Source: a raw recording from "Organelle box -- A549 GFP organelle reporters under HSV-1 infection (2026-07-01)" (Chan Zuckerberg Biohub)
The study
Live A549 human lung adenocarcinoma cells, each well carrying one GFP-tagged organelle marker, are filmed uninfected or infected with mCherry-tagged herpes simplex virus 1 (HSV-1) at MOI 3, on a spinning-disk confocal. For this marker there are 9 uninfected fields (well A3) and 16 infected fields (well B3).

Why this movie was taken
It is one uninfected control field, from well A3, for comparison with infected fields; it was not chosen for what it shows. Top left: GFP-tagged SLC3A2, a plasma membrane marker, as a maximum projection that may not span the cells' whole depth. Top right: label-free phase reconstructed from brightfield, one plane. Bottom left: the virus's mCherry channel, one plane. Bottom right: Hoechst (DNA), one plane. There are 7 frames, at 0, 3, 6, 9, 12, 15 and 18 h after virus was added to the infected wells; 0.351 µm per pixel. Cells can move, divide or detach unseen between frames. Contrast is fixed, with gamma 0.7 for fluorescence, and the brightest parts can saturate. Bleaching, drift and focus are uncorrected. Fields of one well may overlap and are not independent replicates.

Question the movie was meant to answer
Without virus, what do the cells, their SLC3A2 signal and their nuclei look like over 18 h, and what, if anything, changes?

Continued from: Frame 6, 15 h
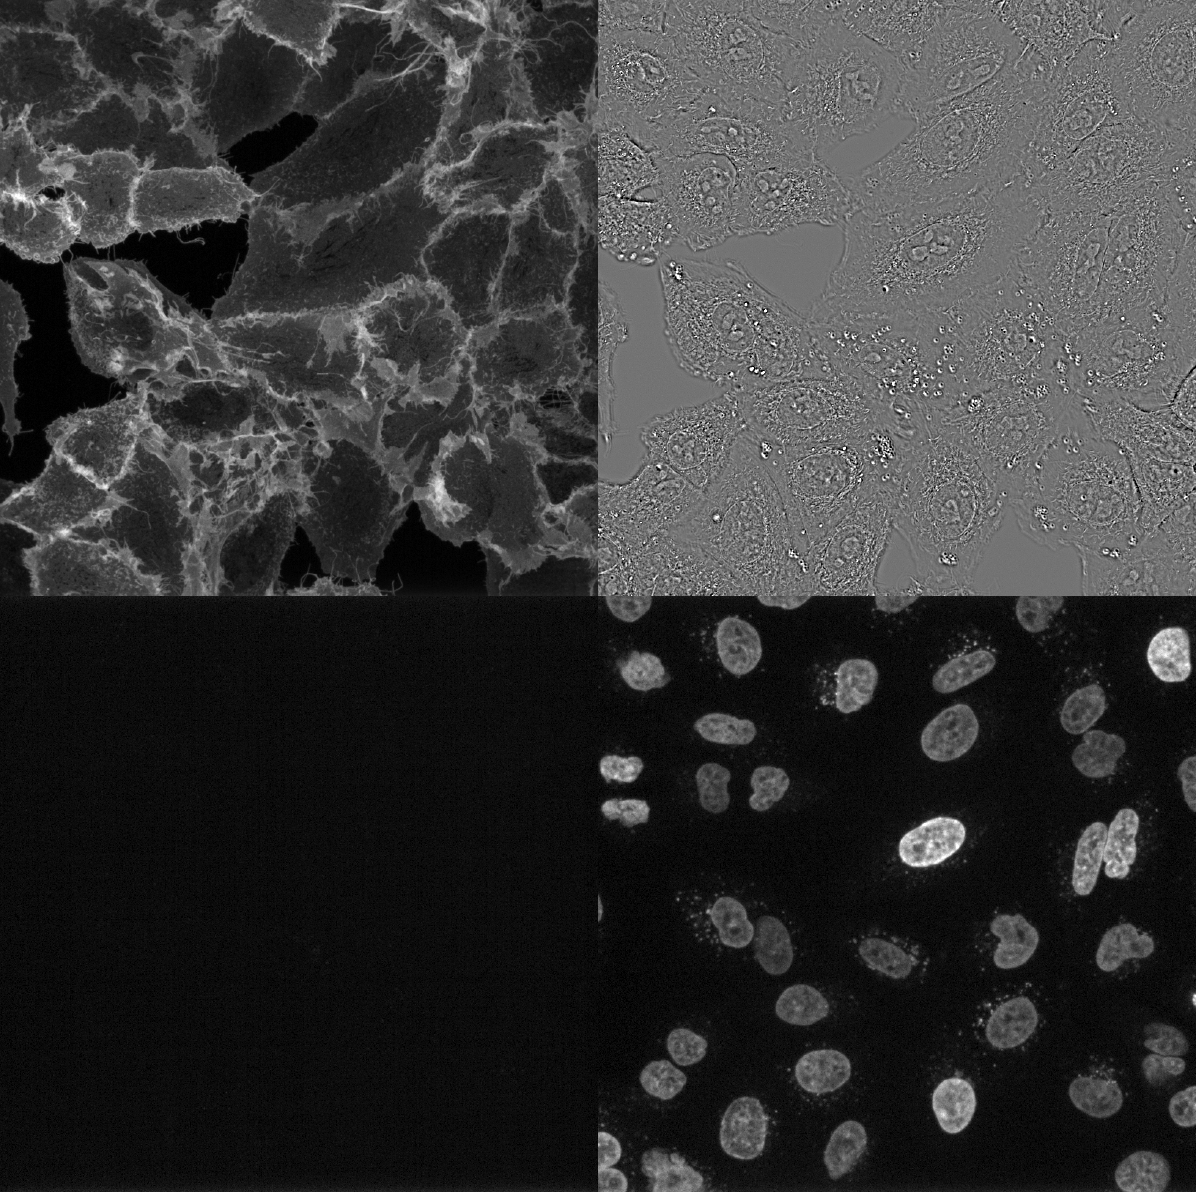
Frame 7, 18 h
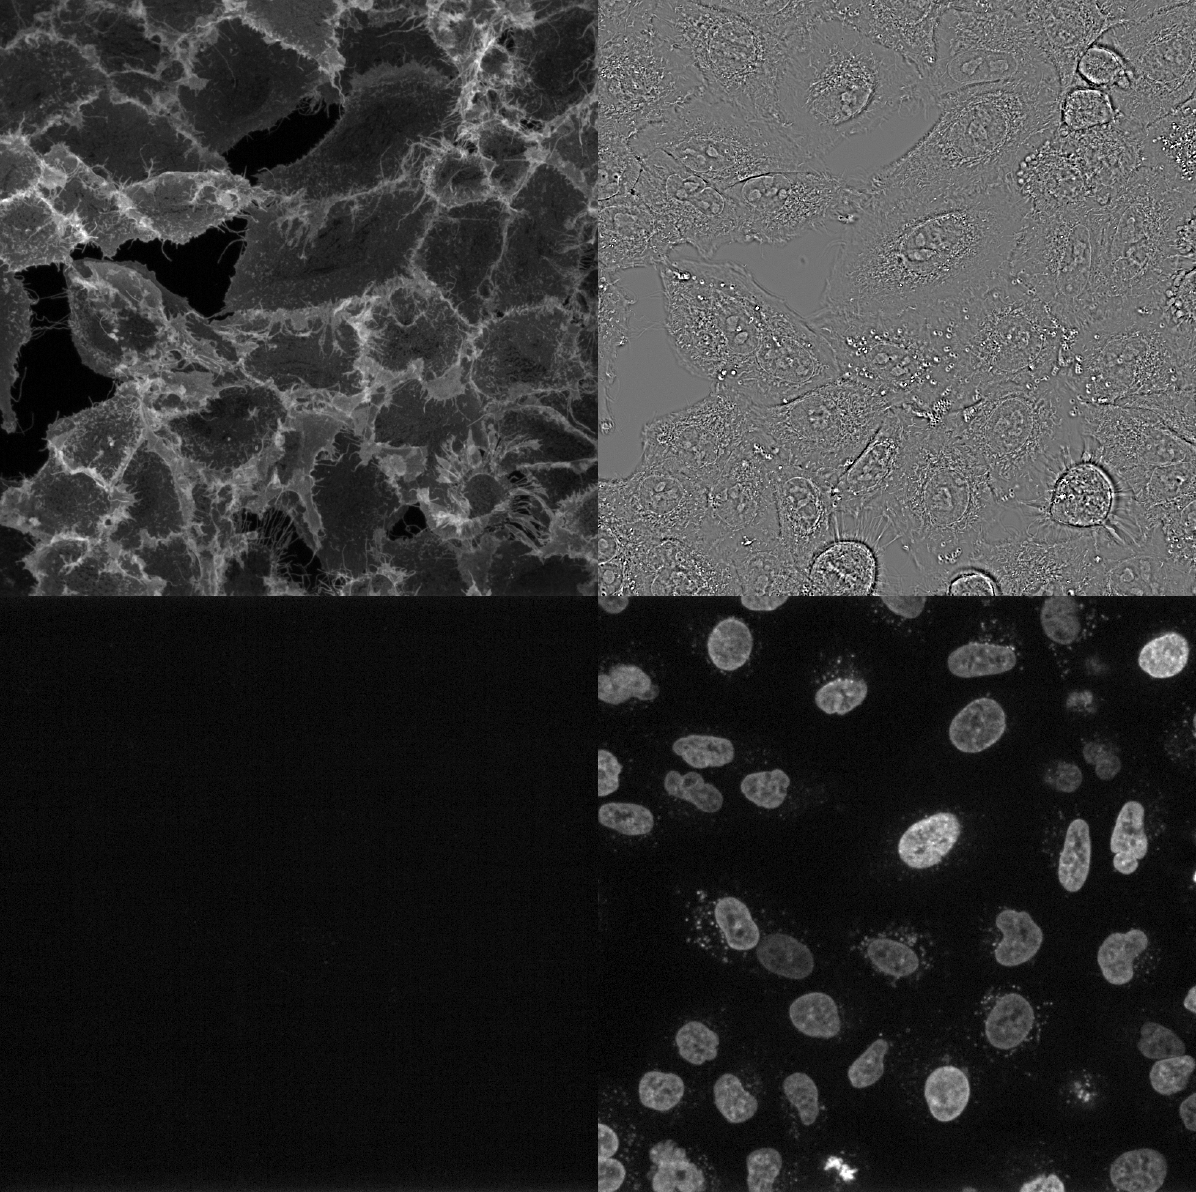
The uninfected cells are proliferating, and mitosis is finally caught directly. At the lower edge a cell has rounded up, its chromatin condensed into an irregular bright mass, fitting prometaphase or metaphase. This supports the earlier inferred divisions. A second cell at lower right has rounded on radial SLC3A2-lined retraction fibres, which keep it tethered; it is probably mitotic too, its faint Hoechst signal suggesting that its chromosomes lie above the imaged plane.

At upper right, two small rounded cells lie side by side with faint, out-of-plane chromatin, probably new daughters still to flatten, though death is not excluded. Just below, two dim small nuclei replace one, and two more pairs at lower left suggest further unseen divisions. The small, bright far-left nuclei have enlarged and dimmed, as G1 predicts.

SLC3A2 persists on contacts and protrusions over 18 h, and the virus channel stays empty. Rounding, lobed nuclei and local Hoechst changes therefore occur without infection, and rounding alone cannot be read as a viral effect.

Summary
Uninfected A549 cells migrate, spread and proliferate, and SLC3A2 stays on their surface throughout. At 0 h, separate islands carry strong SLC3A2 at contacts, where membranes stack, and on fine edge protrusions. Between 0 and 9 h the cells mainly rearrange and join into a looser-edged sheet. A cell covered in blebs at 0 h has smaller blebs at 3 and 6 h, is smooth and spread by 9 h, and apparently keeps an intact nucleus to 18 h, so its blebbing was reversible.

Division first appears indirectly: one large nucleus gives way to two small ones at the top by 6 h, at right by 9 h, at upper left by 12 h, and in as many as four places by 15 h. Several of these nuclei then enlarge and smooth, as expected in G1. A cell cut by the right edge at 15 h is rounded with very bright chromatin and is probably mitotic. At 18 h one rounded cell shows condensed chromosomes, the only clear mitosis. By then the sheet is nearly closed, apart from gaps at left and top, and radial retraction fibres anchor another rounded cell.

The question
The movie answers the question clearly in qualitative terms for this field, but only partly for the well. Without virus, the cells move from islands (0 h) to a nearly continuous sheet (15 and 18 h): cell-free area falls from about 28% to 5% of the field, and visible nuclei rise from roughly 35 to 45 or more, although cells also cross the field edge. Three other uninfected fields of the well fill in and gain nuclei in the same way. SLC3A2 keeps its surface pattern, while its contacts become more ragged and overlapping from 6 h. Nuclei remain intact, some of them lobed; chromatin condenses visibly at 18 h. No clear death is seen in this field, though another uninfected field holds a persistently blebbed cell with a compact nucleus, and the virus channel stays empty. SLC3A2 amount, division rate and mitosis length cannot be judged from one projection every 3 h, and no infected field is shown here.

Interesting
1. Rounded cells accumulate at 18 h: about five, including one cut by the lower edge, against one, cut by the right edge, at 15 h. Chance is the simplest reading, because three other uninfected fields of the well show rounded or mitotic cells scattered over the 18 h with no shared rise at the end. Mitotic delay from light or Hoechst remains possible; strong illumination prolongs mitosis in other human cells (PMC10620154). Rounding is certain, mitosis in most is not, and the cause is a guess. Imaging every 5–10 min, with and without Hoechst, would test this.

2. Two strongly lobed nuclei in the central island become kidney-shaped between 6 and 18 h as their cells spread. Cell tension may smooth the nuclear envelope. The change is fairly clear; the cause is uncertain, and rotation could contribute. Micropatterned spreading, myosin inhibition and 3D lamin imaging would test it.

3. The brightest large nucleus, in a very broad central cell, apparently persists for 18 h, while a similarly bright neighbour probably divides by 9 h. It may be polyploid, or slow or arrested in G2. Persistence is fairly sure; the cell-cycle state is speculative. Calibrated DNA content, a FUCCI reporter and longer tracking would separate these.

